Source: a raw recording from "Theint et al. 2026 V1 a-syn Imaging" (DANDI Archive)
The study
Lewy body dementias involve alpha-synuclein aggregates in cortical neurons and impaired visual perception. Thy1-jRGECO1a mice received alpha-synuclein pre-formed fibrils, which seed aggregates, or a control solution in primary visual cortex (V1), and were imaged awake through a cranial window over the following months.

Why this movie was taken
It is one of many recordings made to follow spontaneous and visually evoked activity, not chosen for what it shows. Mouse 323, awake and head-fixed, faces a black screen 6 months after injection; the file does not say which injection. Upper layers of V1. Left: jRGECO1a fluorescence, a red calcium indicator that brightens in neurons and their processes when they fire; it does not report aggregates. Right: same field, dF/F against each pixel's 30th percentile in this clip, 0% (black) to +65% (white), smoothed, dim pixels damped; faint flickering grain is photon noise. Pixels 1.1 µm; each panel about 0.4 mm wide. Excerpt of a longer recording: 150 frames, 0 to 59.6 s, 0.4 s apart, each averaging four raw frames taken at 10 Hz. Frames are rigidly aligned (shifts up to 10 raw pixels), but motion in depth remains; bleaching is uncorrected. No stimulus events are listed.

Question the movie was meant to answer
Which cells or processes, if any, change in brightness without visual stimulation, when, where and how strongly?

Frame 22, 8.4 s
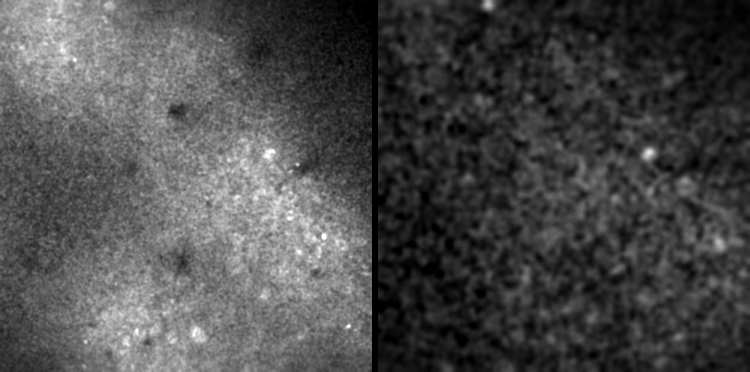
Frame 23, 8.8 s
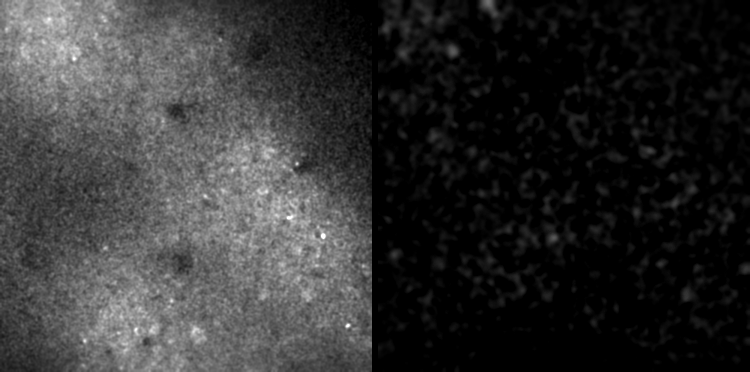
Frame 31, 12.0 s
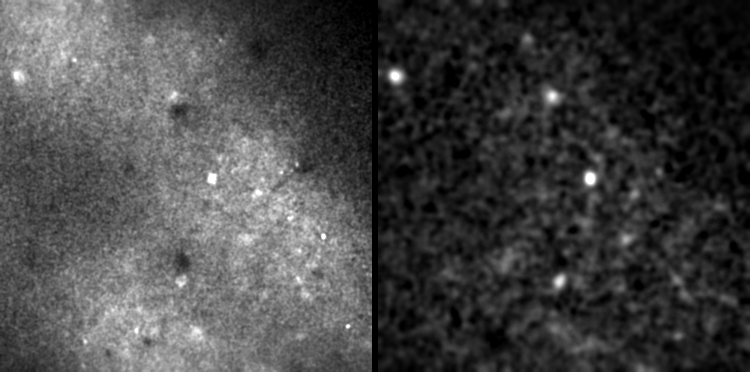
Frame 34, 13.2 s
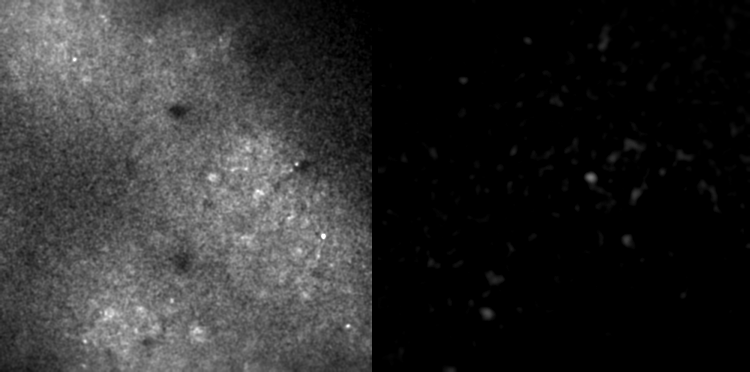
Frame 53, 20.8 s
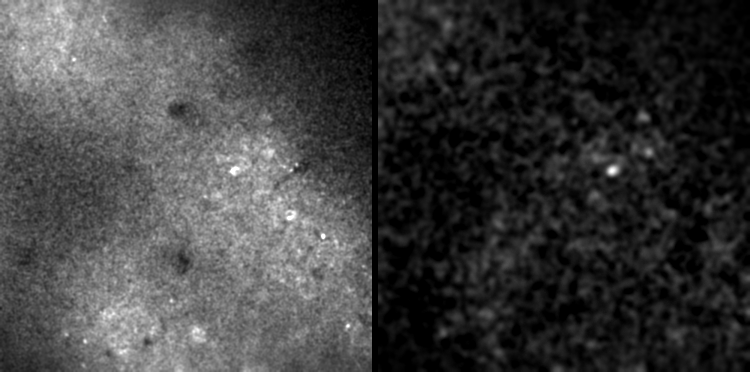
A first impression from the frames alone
A widely spaced trio active at 12.0 s is active again together at 15.2 s, with two members back at 22.0 s. Seen in frames: three of the four sites that flare at 12.0 s (far upper-left, upper-vessel, midway) brighten again together at 15.2 s at the same positions, with weaker neuropil. The far upper-left and upper-vessel sites reappear together at 22.0 s. The far upper-left and midway cells are over 200 µm apart. By the notes, the midway cell's bouts (12.0, 14.0-16.8 and 18.8-19.2 s) each overlap activity in the far upper-left cell. Established: spontaneous V1 activity can recruit recurring groups of co-active neurons. Inference: this may be a small recurring ensemble. The notes describe the single cells but not the repeat of the group. Caveats: all repeats fall in the 11-23 s period when many profiles were better exposed, and few events are available.

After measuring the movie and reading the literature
Three distant V1 spots briefly light up together
In one minute of recording from an awake mouse facing a black screen, three cell-sized spots in visual cortex, about 100 to 240 micrometres apart, brightened together three times within seven seconds, more often than shifted data predict, but never again in the clip, and other groups in this and other mice do the same.

First, what could not be tested: whether the trio recurs outside this 60 s excerpt of a 300 s recording, what the mouse was doing, and which injection it had. A claim of a stable ensemble needs the first two.

What is seen holds up. Three cell-sized spots, 97-242 µm apart, rise 51-70% together at 12.0 s and 33-64% at 15.2 s; two of the three rise again at 22.0 s. The first reader missed a third full bout at about 19.2 s. In all, 3 joint bouts and 8 of 150 frames.

Focus does not explain it: twelve inactive structures keep their contrast between on and off frames, and alignment is flat. Each spot also has solo bouts, so they are not one neuron.

Chance is harder to dismiss at the level of events than of frames. With the defining flare removed, 6 joint frames remain against 0.18 expected (p=0.0005), but these are only 2 bouts (p=0.0145), or p=0.029 after allowing for choosing three of the four 12 s sites. Short shifts that preserve the active period still give p=0.005, and high-passed correlation remains above shifted data. So more than a shared slow rise is likely, on few events.

A discrete recurring ensemble is poorly supported. C drops out at 22 s, the trio is absent in 91 frames after 23.6 s, 7-13 sites are active at each bout, and (39,151) joins all of them. Twenty-four other triples do as well without the flare. Neither AB nor BC exceeds the 95% maximum over all pairs in shifted data. Common drive to a subset of cells remains open.

Could processing have made it? Four-frame averaging blurs order below 0.4 s and can merge near events, but shifted traces carry the same blur. Rigid alignment cannot brighten isolated spots. The dF/F panel was not used for the numbers. The excerpt matters most: it may exaggerate or hide recurrence. Single-plane imaging leaves soma identity inferred.

It is ordinary: 5 of 5 other movies have excess distant correlated pairs, and 4 of 5 have distant triples. The same trio could be sought in none, as fields do not match. The source paper could not be opened; the record is silent. Spontaneous ensembles in awake mouse visual cortex, including ones seen in one session only, are described in PMC8376248; PMC8643497 found resting pair correlations unchanged in a fibril model. Nothing new is left but another example.

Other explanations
1. Common arousal, running or whisking drive. For: 7-13 sites join each bout, frame brightness is higher in on than off frames (101.6 against 97.8; 107 at 12.0 s). Against: correlations survive regression; D silent at 15 s. No behaviour record, so untestable; about 45% as a contributor, overlapping the main explanation.
2. Depth or in-plane motion. Against: 12 inactive structures keep contrast (27.1 on, 28.0 off, difference -0.8±1.0) while A, B, C rise from 9-17 to 30-50 (on frames were picked by the trio, so only the static structures are the test; 6 off frames); similarity flat, shifts at most 0.3 px. About 4%; less secure at 33.2 s, inside a disturbed 30-36 s stretch.
3. Chance plus selection. Bout-level selection-aware p is 0.029, not overwhelming. About 10%.
4. Neuropil glow. Annulus subtracted, spots compact. About 3%.
5. One neuron cut three times. A alone at 9.6 and 45.6-46.4 s, B at 43.6-44.4 s, C at 13.2 s. About 3%.
6. Effect of alpha-synuclein: untestable, injection not stated.

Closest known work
PMC8376248 (passages opened) is nearest: L2/3 pyramidal cells in awake mouse visual cortex, on average 4.57 ensembles per spontaneous session, some lasting 46 days, some found in one session only. Same: area, awake state, recurring co-active groups in spontaneous activity, shuffled null. Different: GCaMP6, multiplane, 5 min sessions, blue screen, locomotion tracked, no fibril model. Nothing is left as new beyond one more example with jRGECO1a.
PMC8643497 (passages opened): striatal fibril seeding, somatosensory cortex; pair correlation unchanged in stationary epochs, raised with whisking. Same: fibril-model cortex in awake mice, pair correlations against circular shifts. Different: area, injection site, indicator, group comparison.
PMC9197391 and PMC11015011: abstract openings only, ensembles in slices and during visual stimulation.

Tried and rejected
Could not run: the trio in the remaining 2400 raw frames, 10 Hz traces, behaviour, other sessions of the same field. Vessel contrast as a depth proxy: correlates with A, B and D (to -0.46) but its annuli contain B and D, so static structures were used. Site detection: 155 positive-going against 15 negative-going peaks at the same threshold, so about a tenth of sites may be noise. AC joint frames alone are weak (p=0.07; 0.04 without the flare), and within 14.0-23.6 s AC p=0.21 and BC p=0.09 although ABC is p=0.003. Lags: no leader at 0.4 s. Random-triple rate of 0.00007 is withdrawn as evidence, because the single hit at 8 frames may be the trio itself; the full census in a check replaces it.

